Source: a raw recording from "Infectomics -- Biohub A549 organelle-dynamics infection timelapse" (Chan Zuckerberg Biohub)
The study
Live A549 human lung adenocarcinoma cells carrying a fluorescent organelle reporter are imaged in 3D over time on Mantis, a label-free and light-sheet microscope, uninfected or infected with Zika or Dengue virus. With this marker the record lists Dengue and uninfected fields.

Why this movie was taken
It is one of 12 Dengue fields (MOI 5, wells B2 and C4), not chosen for what it shows and possibly uneventful. Fields of one well can overlap. Top panel: green, TOMM20 (mitochondria); magenta, mCherry viral infection sensor. From general knowledge, not the record, such sensors are anchored in the endoplasmic reticulum and move into the nucleus once cut by the viral protease. Bottom panel: label-free phase of the same field, one plane. 50 frames, 28 min apart, from 4.5 to 27.37 h after infection (taking the archive's 'hours post perturbation' as the first frame); 0.189 µm per pixel. Fluorescence is a projection that may not span the cells' whole depth, shown with gamma 0.7 and fixed contrast; the brightest parts can saturate. Bleaching, drift and focus are uncorrected.

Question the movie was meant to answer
What do the mitochondria, the sensor signal and the cells' form do over this period of exposure to Dengue virus, and does this differ between cells?

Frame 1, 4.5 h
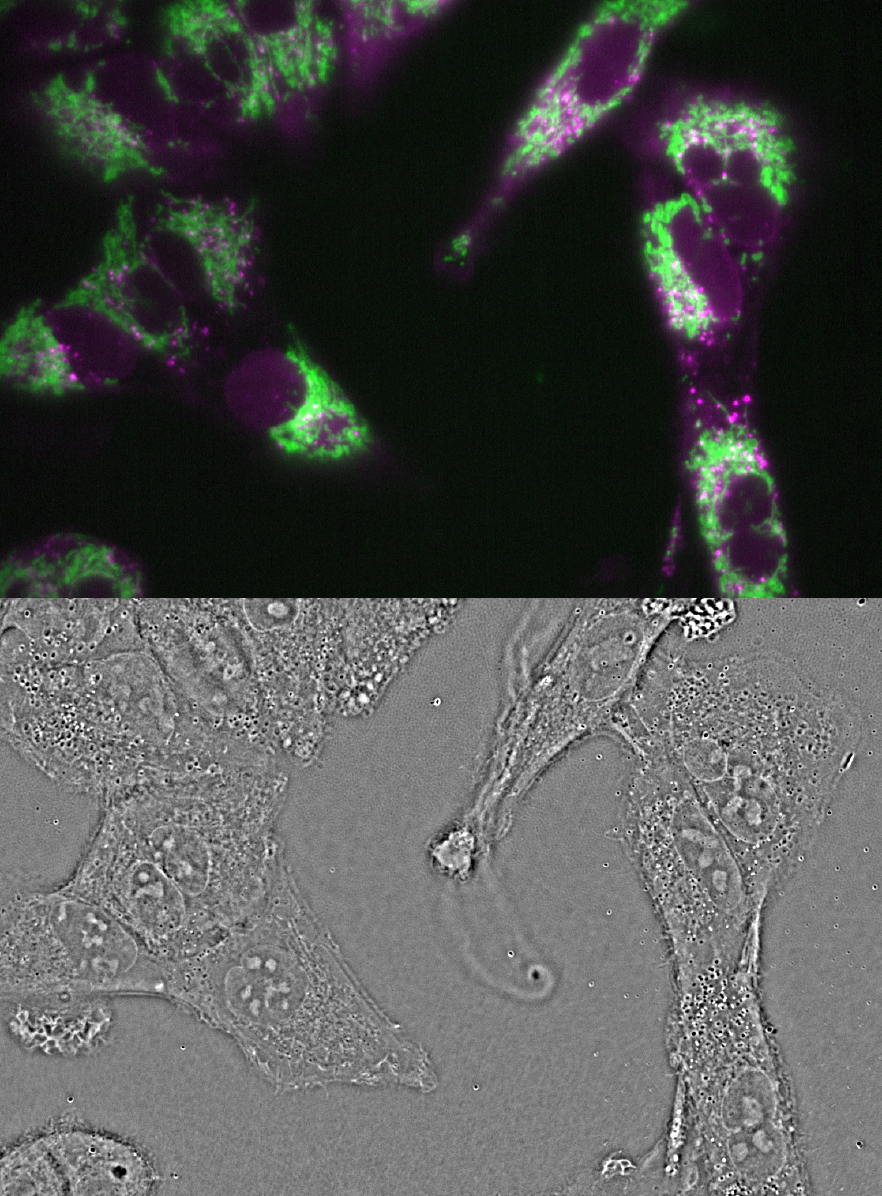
These are A549 lung epithelial cells early in exposure to Dengue virus. Mitochondria, marked by the outer-membrane import receptor TOMM20, form a network that microtubule motors distribute and that fusion and fission remodel. Dengue enters by endocytosis, and its RNA is translated and copied on ER membranes. The viral protease NS2B-NS3 made there should cut the sensor and send mCherry into the nucleus. In other work, this protease also cleaves mitofusins, and NS4B lengthens mitochondria by inhibiting DRP1, so network shape could shift either way.

At 4.5 h the cells look healthy: they are spread, with smooth nuclear outlines, clear nucleoli and many small granules, probably lipid droplets and vesicles. Mitochondria crowd around nuclei as short rods and threads, often to one side, and a few occupy the tail tip of the elongated cell. One cell at right holds nuclear compartments of unequal size, so some abnormality precedes any late viral effect.

The sensor is mostly in cytoplasmic puncta, possibly lysosomes holding acid-resistant mCherry, over a faint haze. Several nuclei already carry a weak, even signal. So early, this is more likely baseline leakage or out-of-focus light than cleavage, so only a rise within a cell would indicate infection.

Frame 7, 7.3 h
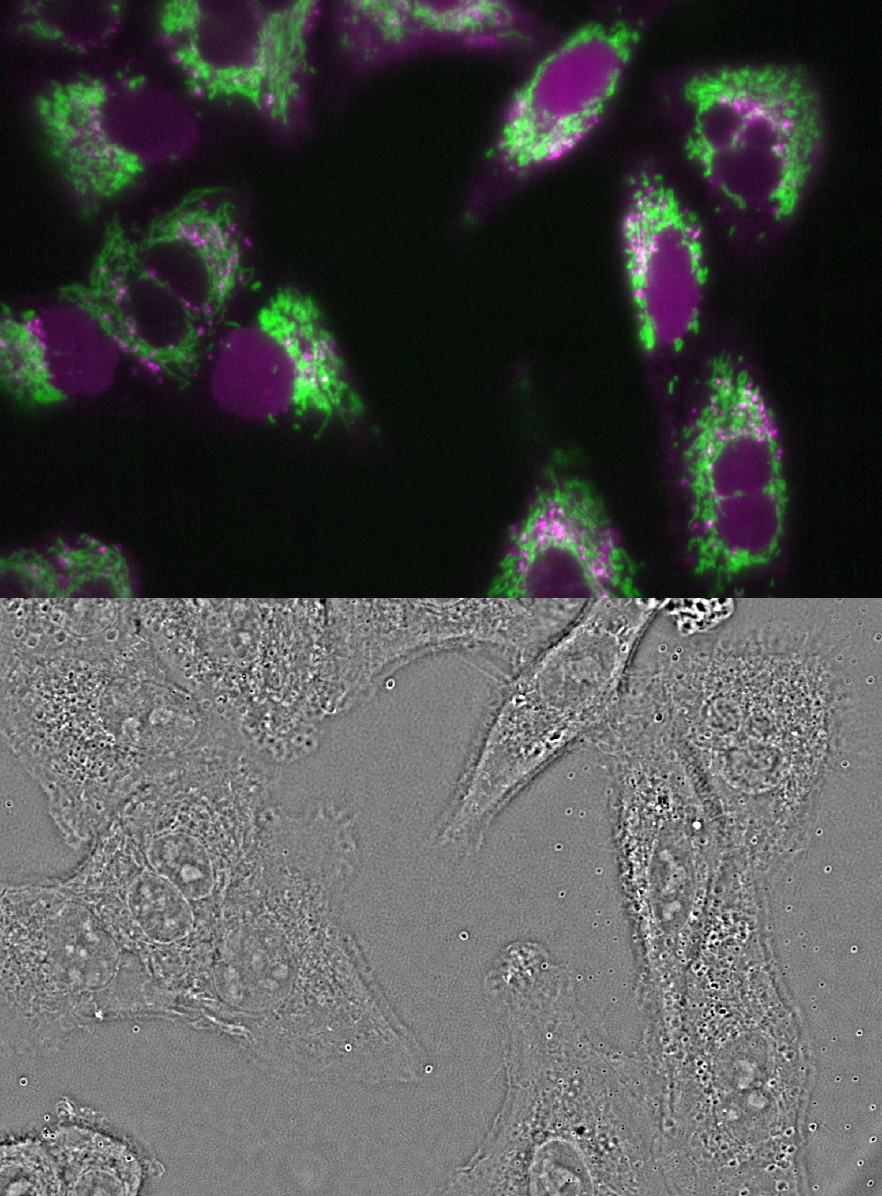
Several cells are now accumulating mCherry in their nuclei, so the sensor is probably being cleaved as Dengue polyprotein is translated at the ER. Since 4.5 h the nuclear signal has risen gradually, more than twofold in the elongated cell and nearly twofold in the narrow cell to its right and the triangular cell, which started dimmer. The adjoining pair at left keeps dark nuclei, so a uniform illumination change is unlikely. Uninfected cells carrying the sensor keep nuclei darker than their cytoplasm over the same hours, so spontaneous leakage is an unlikely cause of the rise. Cells may differ in viral dose, replication timing or sensor level. Cytoplasmic puncta persist.

The mitochondria remain threads and short rods, with no general fragmentation or collapse. In the narrow cell, the main mitochondrial mass shifts from below the nucleus to above it, mostly after 6.4 h, probably through cytoskeletal repositioning as the cell moves. Another cell migrates in from below, sending thin mitochondria into its protrusion, while the elongated cell's tail shortens and re-extends. These cells are still motile and well attached, so any early viral protein production has not visibly impaired them.

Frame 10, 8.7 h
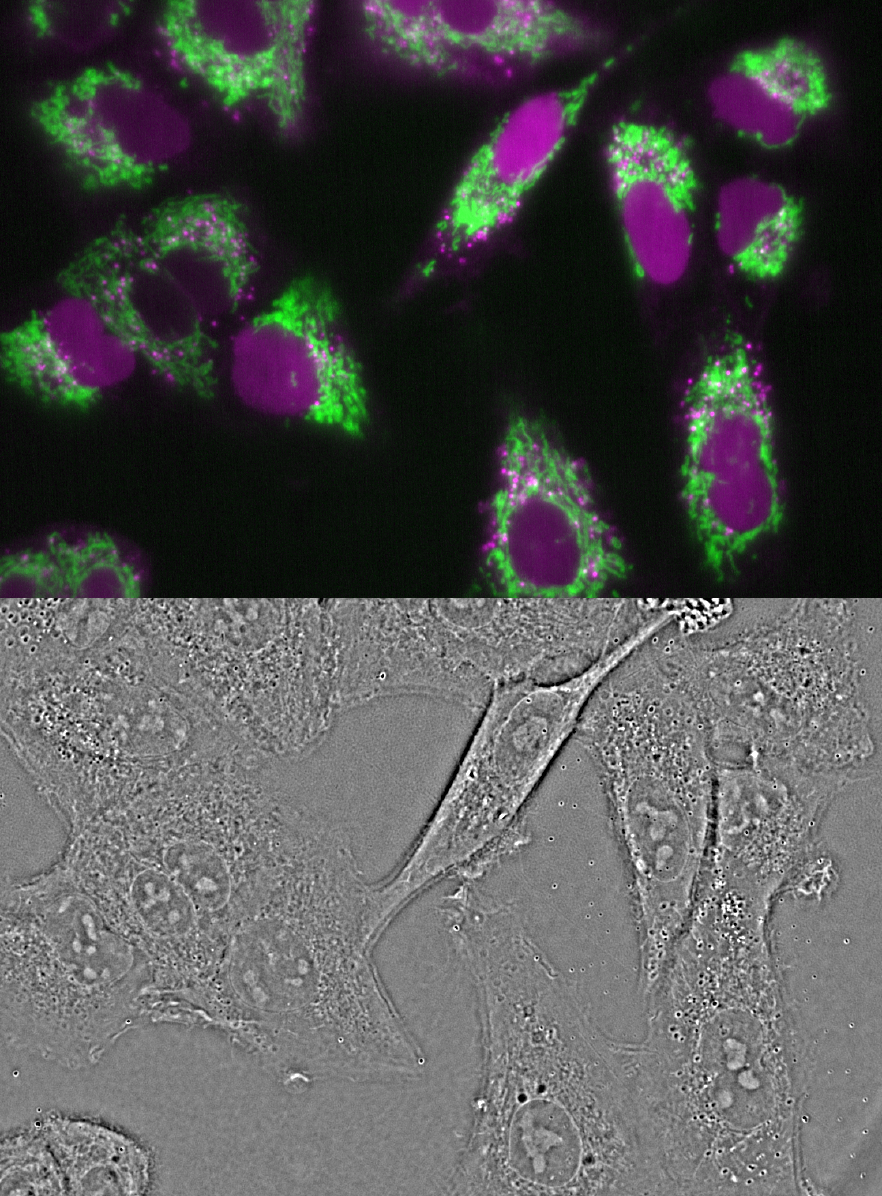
The cell at upper right, the one with the unevenly lobed nucleus, has divided, so exposure to Dengue has not stopped it completing mitosis. At 7.3 h it was still flat, but its nucleoli had given way to coarse, granular chromatin, so it was probably already in prophase. By 7.8 h it is in late division: two rounded daughters hang on retraction fibres, with mitochondria scattered around each. By 8.2 h both are flattening and have re-formed nuclei, and by 8.7 h their mitochondria are gathered beside the nucleus. The daughters' nuclear mCherry does not by itself show new cleavage, because envelope breakdown mixes the pools and re-import then concentrates any nuclear-targeted product.

The stronger evidence comes from cells that did not divide. Nuclear mCherry keeps rising in the elongated and narrow cells while the left-hand pair stays dark, which supports differing infection progress. In the lower-right cell, the mitochondria that crossed the nuclear waist draw back to its edges, but the nucleus stays two-lobed.

The elongated cell is drawn into a long spindle, its upper process thinned around a string of mitochondria. Networks remain thread-like.

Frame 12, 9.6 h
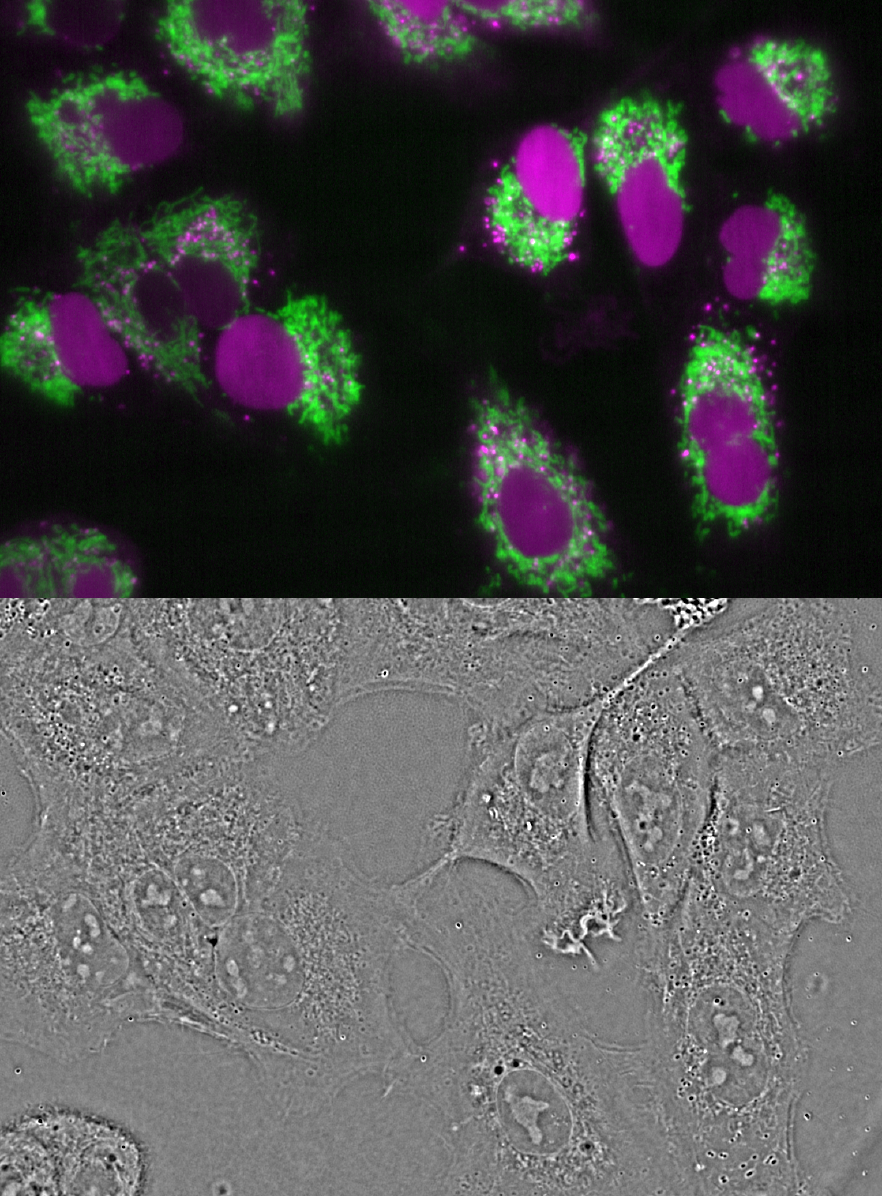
The elongated cell switches from a stretched spindle to a broadly spread form, so its adhesion and actin machinery still work despite having the strongest nuclear mCherry here. A small ruffle on its flank at 9.2 h becomes a broad, ruffled lamella by 9.6 h, probably driven by Rac and Arp2/3 actin assembly, while its upper process thins to a strand. Mitochondria leave that process and gather below the nucleus, which becomes broader as the cell reshapes. Some of its brightening could reflect that reshaping, but the earlier rise began without it.

The lower cell advances and meets the left-hand cells. The two daughters spread with mitochondria beside their nuclei, and the lower daughter's nucleus now looks notched.

The dark left-hand nuclei share one surrounding mitochondrial network, so this "pair" may be one binucleate cell. The lower-right nucleus keeps its waist, with mitochondria at the notch. No general mitochondrial fragmentation is evident.

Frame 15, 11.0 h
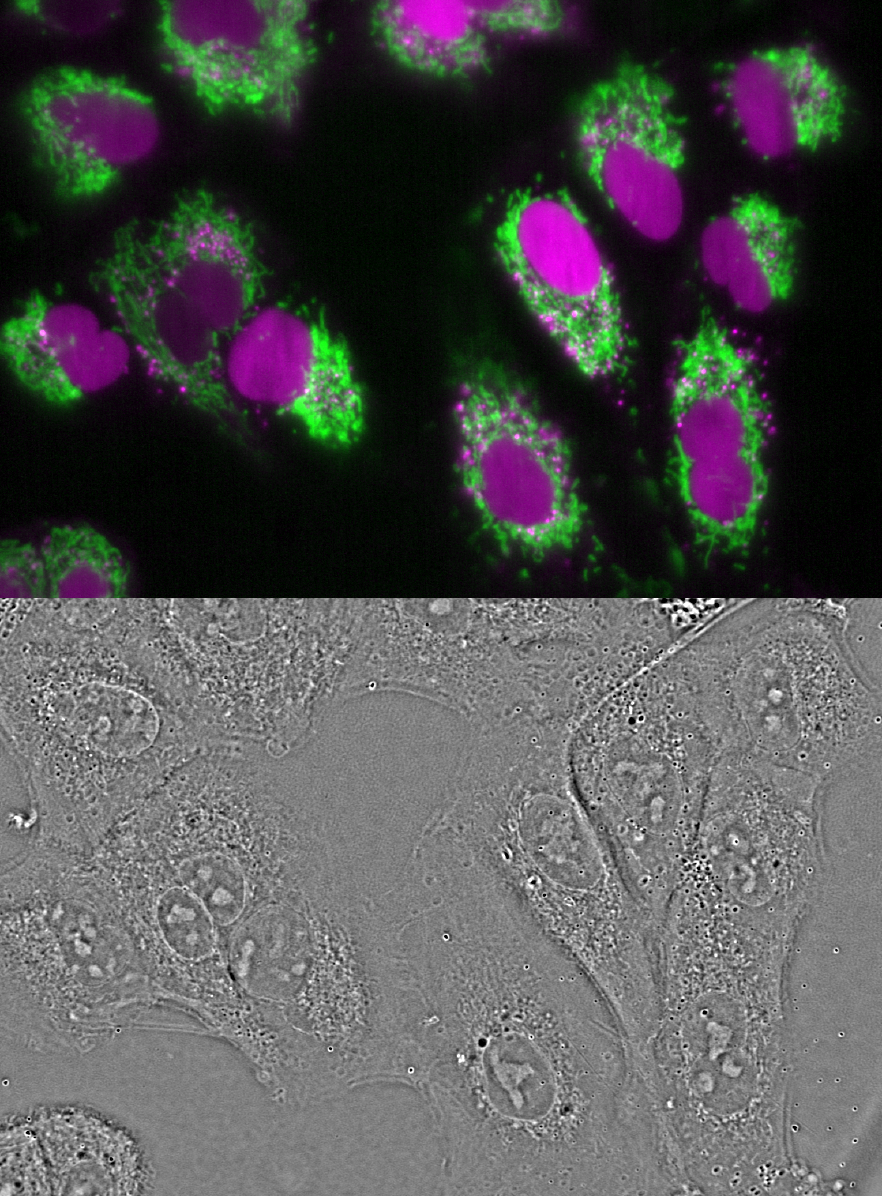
The elongated cell has turned its broad spread into directed migration, so it stays motile and attached while its nuclear mCherry keeps rising. It no longer stands alone: a cell at the upper edge has brightened quickly since 10.1 h and now about matches it, so cells reach similar signals at different times. By 10.1 h the ruffle is gone, and the elongated cell extends a tapered process toward the lower cells. Its nucleus then follows, probably pulled by actomyosin and microtubule motors. A thin file of mitochondria enters the process at 10.1–10.6 h, then mostly disappears by 11.0 h, probably drawn back or out of focus. The remaining network is dense and now flanks the nucleus.

The narrow cell no longer supports a steady rise: its nuclear mCherry levels off, without evidence that cleavage has reversed. The possible binucleate cell stays darkest, so the cells still differ.

The lower cell closes the gap beside its left neighbours by spreading. The far-left nucleus becomes notched by 10.6 h, though the daughters show that notching need not be viral. Mitochondria remain thread-like.

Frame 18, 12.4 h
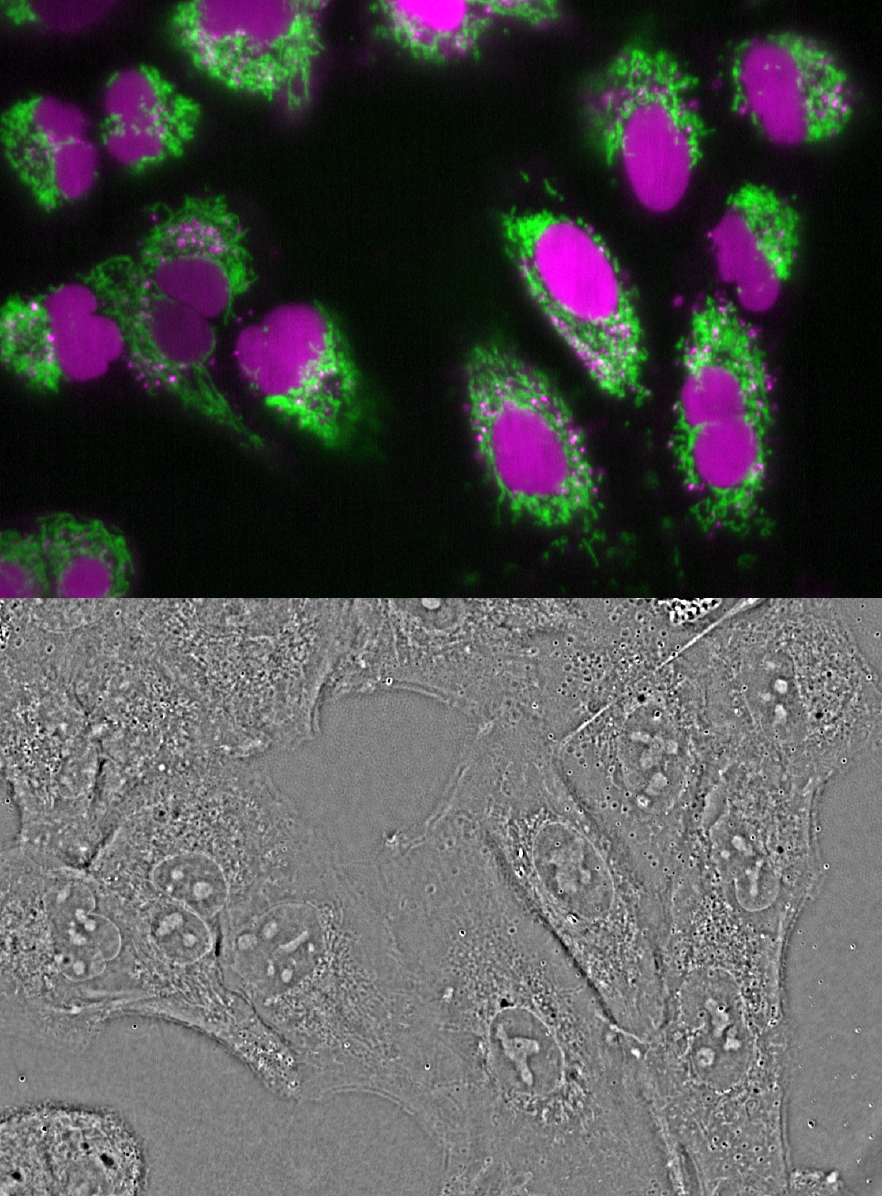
The upper-left cell divides within about an hour and a half, a second sign that exposure to Dengue virus has not blocked the cell cycle here. At 11.0 h it still has a smooth nuclear envelope. By 11.5 h the envelope is gone, mCherry has spread through the still-flat cell, and mitochondria are dispersed. By 12.0 h two rounded daughters are pinching apart, and by 12.4 h they have flattened, with mCherry back in lobed nuclei. This supports the earlier mixing argument: nuclear mCherry is a soluble pool that probably re-enters by nuclear import, so the daughters' nuclear signal need not reflect new cleavage.

In non-dividing cells, nuclear mCherry rises modestly in the lower and narrow cells, so the narrow cell's plateau was temporary. The elongated cell still brightens, but the cell at the upper edge overtakes it and reaches the limit of the display, so any further rise there cannot be read. The dark pair now differs, its upper nucleus brighter than its lower, which weakens the binucleate reading unless depth or overlap explains it.

Mitochondria remain thread-like, without general fragmentation.

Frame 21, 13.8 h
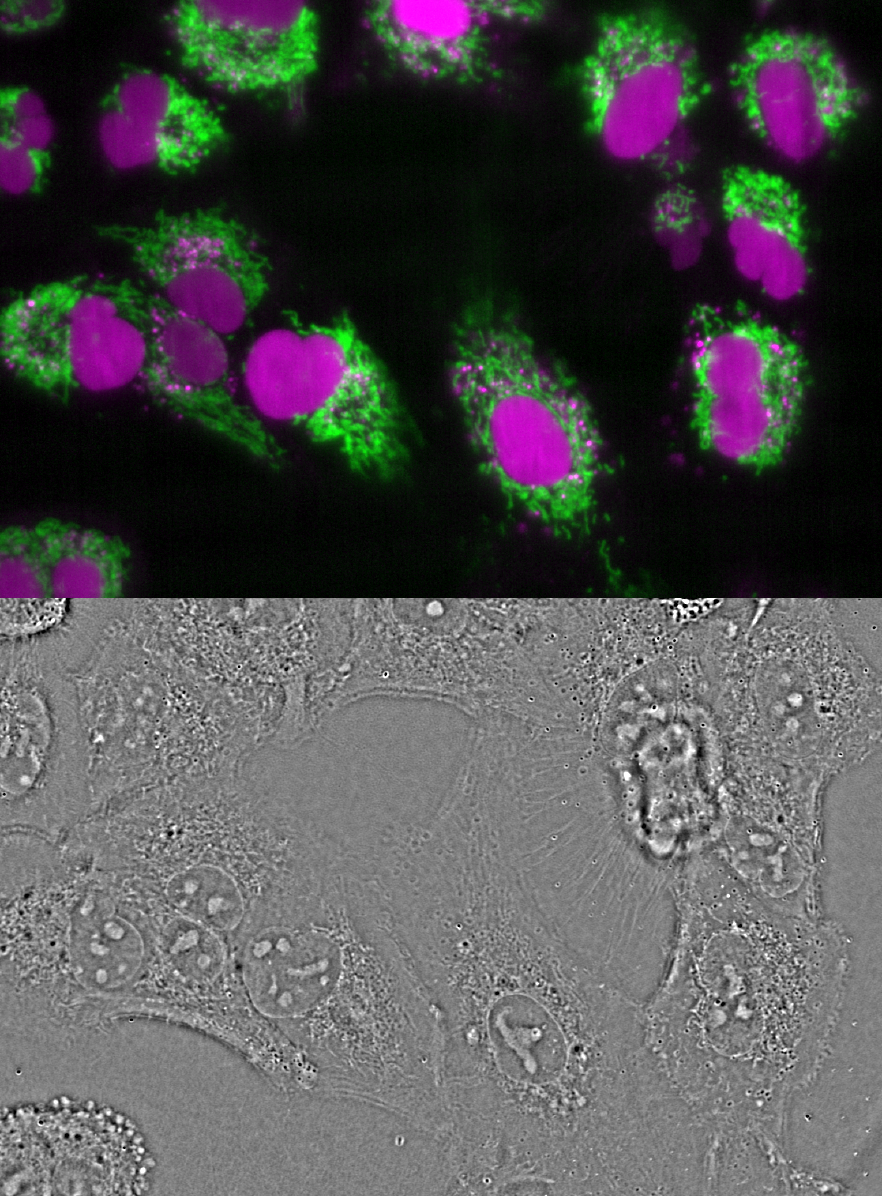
The elongated cell, the brightest for mCherry in its nucleus among the cells fully in view, abruptly rounds up and most likely enters division. At 12.9 h its nucleus still has nucleoli; by 13.4 h they have dissolved into granular chromatin inside an intact, mCherry-filled nucleus, the state the first dividing cell showed one frame before it split. By 13.8 h a two-ended, bulging body lies beside the narrow cell, with retraction fibres fanning back over the ground it occupied and two separate mitochondrial clusters. Apoptosis also contracts cells, but the lost nucleoli favour mitosis. Only some mitochondria and dim, diffuse mCherry remain visible, because the nuclear pool has probably mixed and most of the body has risen above the projected depth, so this is not evidence of mCherry loss.

Nuclear mCherry now rises in the former dark pair too, still lowest in its lower member. The upper-left daughters separate and spread. The lower-left cell grows a row of marginal blebs, suggesting cortical contraction. Mitochondria in attached cells stay thread-like.

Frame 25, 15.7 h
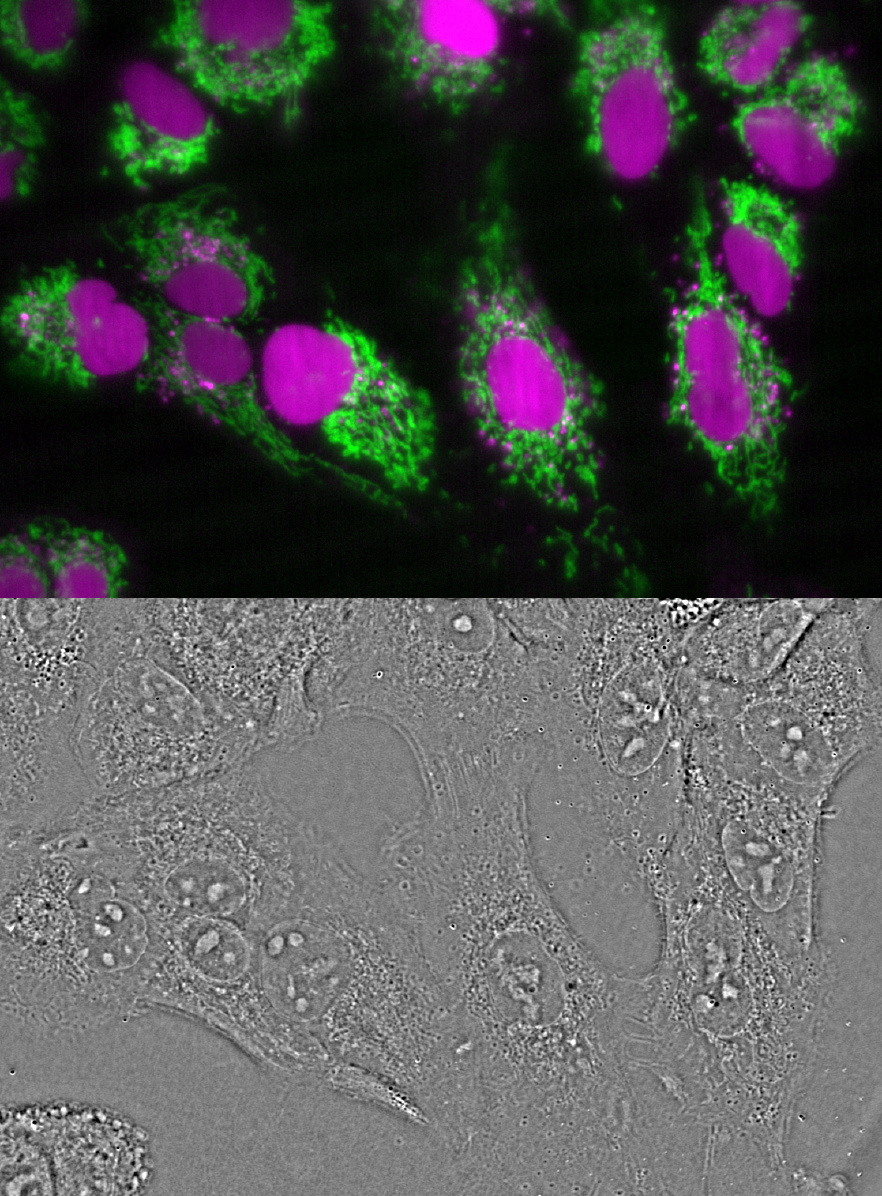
The rounded cell now moves off its ground, probably completing division, although both daughters cannot be followed. At 14.3 and 14.8 h two rounded bodies lie near the upper-right cells, one granular beside the narrow cell and one at the upper edge. They would fit two daughters, but the edge body could instead have entered from outside. By 15.2 h one smooth dome remains in view, and by 15.7 h an attached cell lies there with a lobed nucleus, nucleoli and thread-like mitochondria. Its nuclear mCherry is moderate, which fits mixing and sharing at mitosis or a different cell. The other body is no longer identifiable.

Neighbours use the vacated ground. The lower cell extends a process upward, and from 14.8 h the lower-right cell sends a file of mitochondria along a new process, probably on microtubules. The lower member of the former dark pair stretches its mitochondria along a trailing edge, while its nuclear mCherry remains among the weakest. The upper-left daughter's nucleus rounds out, and the lower-left cell's blebs subside, making that a reversible contraction. No general mitochondrial fragmentation appears.

